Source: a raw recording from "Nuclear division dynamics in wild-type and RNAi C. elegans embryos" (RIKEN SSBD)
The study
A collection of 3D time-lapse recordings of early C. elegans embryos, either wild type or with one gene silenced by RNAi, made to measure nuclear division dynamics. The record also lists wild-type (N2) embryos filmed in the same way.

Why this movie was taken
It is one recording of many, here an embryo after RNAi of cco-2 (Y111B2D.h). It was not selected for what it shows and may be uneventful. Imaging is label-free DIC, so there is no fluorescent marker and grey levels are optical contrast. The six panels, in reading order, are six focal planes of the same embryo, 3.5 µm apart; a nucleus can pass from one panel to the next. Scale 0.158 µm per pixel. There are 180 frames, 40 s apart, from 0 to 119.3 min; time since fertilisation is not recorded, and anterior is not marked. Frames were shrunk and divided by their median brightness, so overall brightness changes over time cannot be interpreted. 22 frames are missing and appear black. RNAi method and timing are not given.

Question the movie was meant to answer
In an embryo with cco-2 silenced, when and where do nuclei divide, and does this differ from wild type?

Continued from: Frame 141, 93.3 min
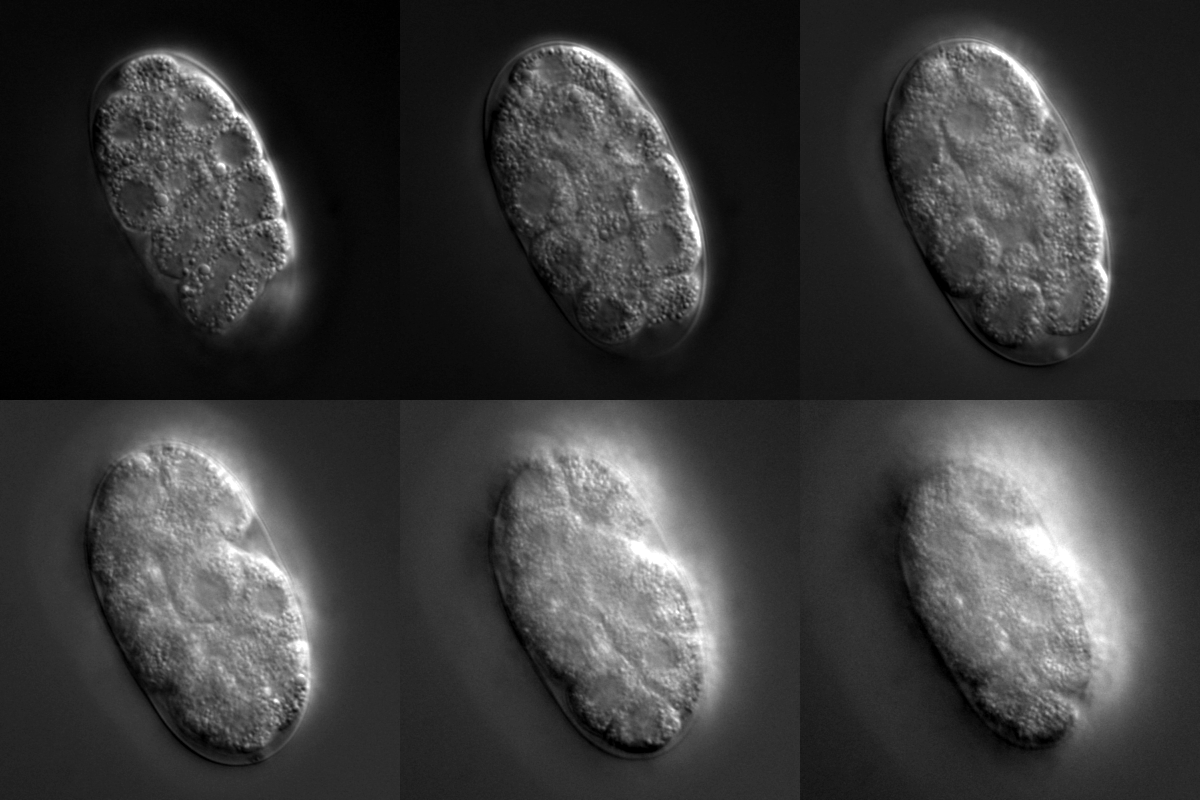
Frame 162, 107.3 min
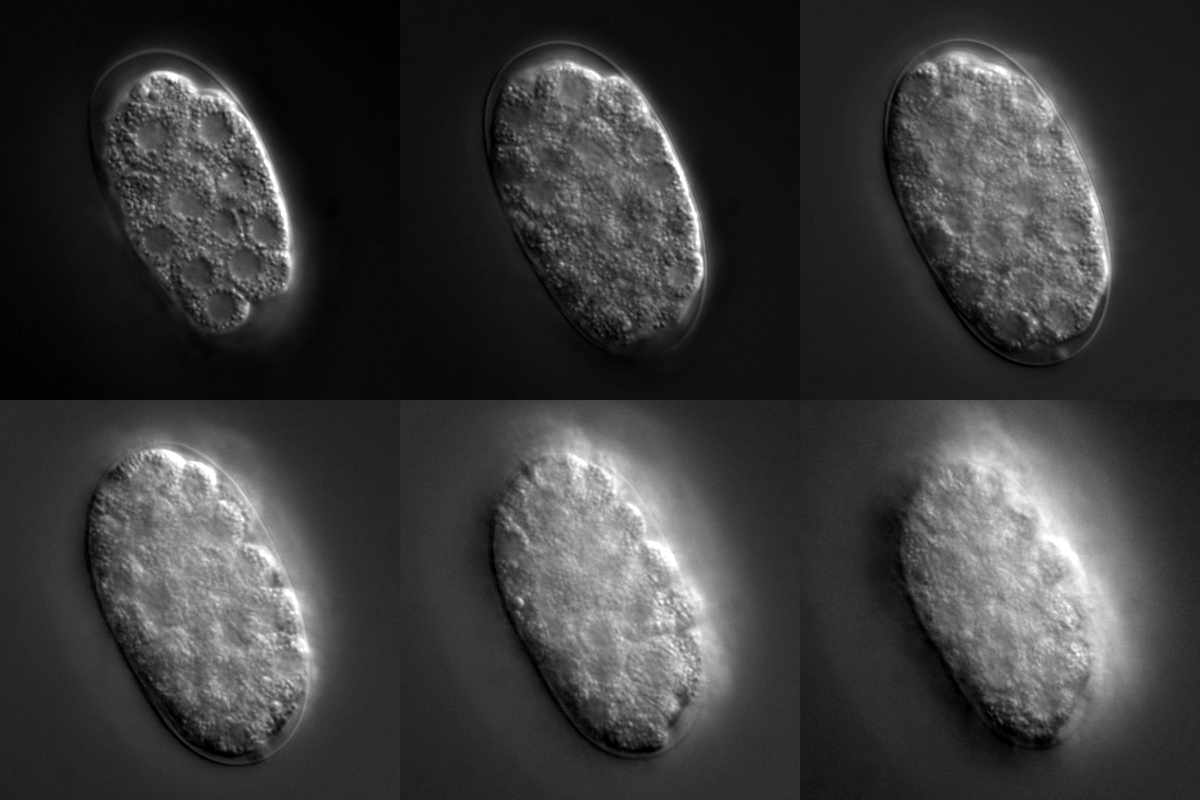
The AB round finishes, and the two internal endodermal cells then enter mitosis together after an unusually long interphase. The anterior cell with the spindle has divided by 95 min, and a large dorsal cell nearer the middle elongates and divides around 95–97 min. Small nuclei then sharpen and grow in the anterior and middle cells through 107.3 min, as envelopes close and nuclei swell by import. The embryo now has roughly fifty cells.

The central nuclei that are probably Ea's and Ep's stay clear until about 101 min and fade together by 103.3 min, leaving a broad granule-poor area in Ea. This is about 46 min after E itself entered mitosis. In normal embryos Ea and Ep also cycle for about 40–42 min, against 22–24 min for the MS daughters, because P2 signalling raises wee-1.1 in E [PMC4152275]. The pause therefore suggests that endoderm was specified. Their daughters are not resolved.

The ventral cleft narrows from 100.0 min. At about 102 min a thin cell profile lies along it, and by 107.3 min small rounded cells form a scalloped surface instead, consistent with neighbours closing over the ingressed cells. At the posterior pole, cells in the upper planes draw away from the eggshell, probably as the embryo repacks. Nothing clearly indicates a cco-2 delay.

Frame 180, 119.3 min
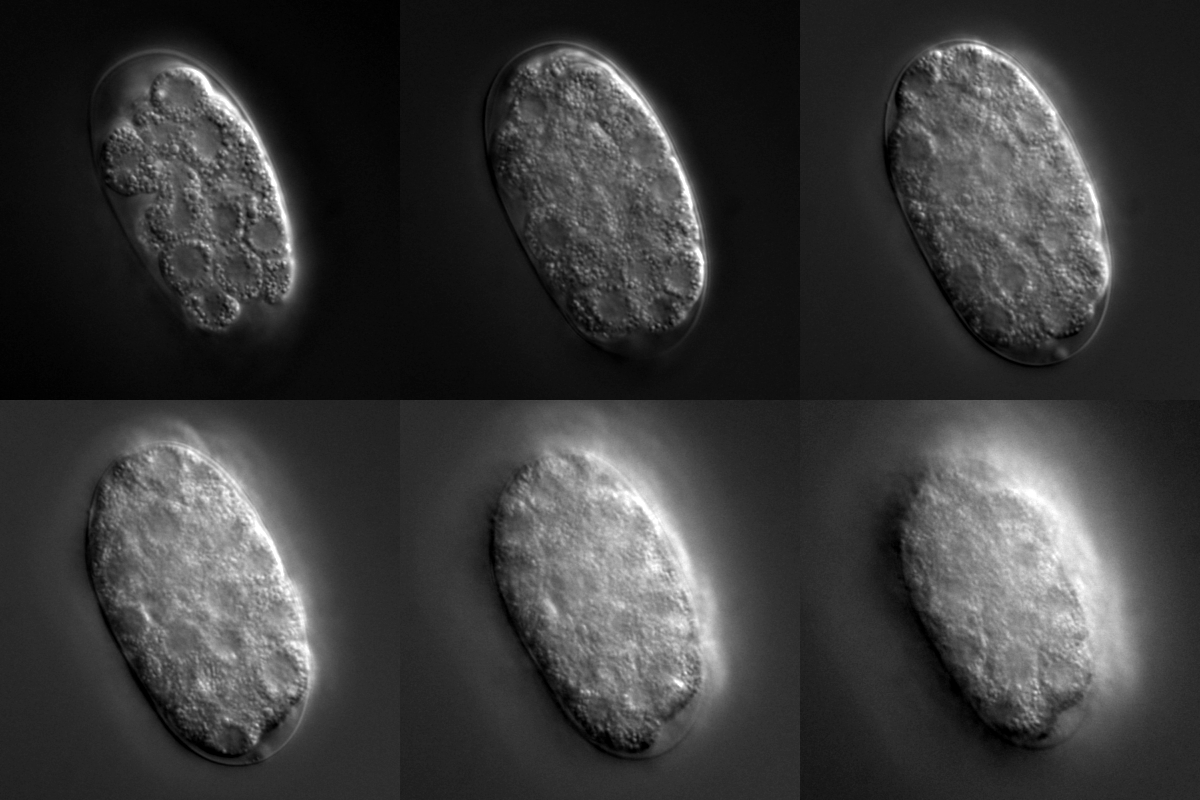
The embryo spends most of this interval in a long interphase, and its posterodorsal surface cells are probably starting another round of mitosis as the recording ends. In the uppermost plane most nuclei, anterior and posterior, stay large and crisp through about 115 min. By 117.3–118 min a posterodorsal cell has rounded up and bulged from the surface, with granular cytoplasm in place of a clear nucleus. At 119.3 min a deep cleft separates it from a mid-body cell whose nuclear area is now elongated. Rising cortical tension at mitotic entry would explain the rounding, though no spindle or furrow is resolved and repacking could open the cleft. Its position suits a C descendant: the C cells last entered mitosis about 32 min earlier. A posterior AB cell is also possible, about 26 min after its round began. Other nuclei remain crisp, so entry is staggered.

Deep on the ventral side, the scalloped surface smooths by 119.3 min as cells widen their contacts, so the site of probable endodermal ingression is now closed over.

Cycles this long are normal at this stage. Division order and approximate timing thus show no clear cco-2 defect, though a modest delay is not excluded and the knockdown's strength is unknown.

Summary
A C. elegans zygote partitions its cytoplasm through rapid divisions inside a fixed eggshell, so cells and nuclei shrink as they multiply. Spindles, contractile furrows and cell contacts set where the daughters lie, and unequal divisions separate lineages with different clocks. The pronuclear complex lost its outline by 3.3 min, and the zygote cleaved at 6.7–10 min into a larger AB, on the polar-body side, and a smaller P1. AB furrowed at 20–22 min and P1 by 22.7 min.

The AB daughters divided around 34–35 min, EMS at 38 min and P2 at 41–43 min, giving probably eight cells. The AB lineage reached eight cells at 50–54 min. MS then entered mitosis at about 54 min, E at 56 min, C at 61 min, the AB cells nearly together at 66–67 min, and P3 at 67–68 min, giving about 24 cells. MS daughters followed near 76 min, C daughters near 85 min and AB again from about 91 min. The probable Ea and Ep moved inside and entered mitosis only near 102–103 min. A posterodorsal cell was perhaps starting another round at 117 min.

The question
Largely answered for order, partly for timing. The sequence, zygote, AB before P1, then AB daughters, EMS and P2, and later MS, E, C, AB and P3, is that expected of normal embryos. Up to the eight-cell AB stage the pace overlaps wild type. From zygote furrow to AB's anaphase took about 13 min here and about 13–14 min in two wild-type embryos from the same collection. From there to elongation of the AB daughters took 14 min here, 13–14 min in one of those wild types and about 15 min in a second cco-2 embryo. The next AB division came about 29 min after AB's anaphase, against roughly 27 and 29 min in the two wild types.

One later step may be slower: the AB cells divided again about 47 min after AB's anaphase here, against about 43 min in one wild type. With so few embryos, no recorded temperature and no measure of knockdown, that is not evidence of a cco-2 effect, and ineffective RNAi cannot be excluded. Lineage names after about 54 min rest on following nuclei between planes, and are less secure for deep cells.

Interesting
1. Endoderm probably ingressed. The presumed Ea nucleus moved about 6 µm inward between 73 and 95 min, a neighbour came to lie between it and the ventral surface, and the ventral cleft then closed. Mitotic rounding and repacking could contribute; I am fairly confident. Membrane and endoderm markers would show whether Ea and Ep constrict apically.

2. The probable E daughters waited about 46 min between mitoses, while MS daughters took about 21 min. Normal embryos show the same contrast, through high wee-1.1 in E [PMC4152275]; energy limitation could add to it. I am moderately sure of the interval. Lineage tracing with a histone reporter, alongside wee-1.1, ATP and cco-2 measurements in control and RNAi embryos, would separate these causes.

3. The AB daughters' divisions separated cells obliquely (34–35 min), and presumptive ABpl then moved ventrally by 44 min. In normal embryos chiral cortical flow drives a clockwise skew of about 20° at this step [PMC4269833]; neighbours' pushing may help. I am sure of the skew, but its handedness depends on which focal plane is uppermost. Imaging cortical myosin and membranes in 3D, with flow weakened, would test this.

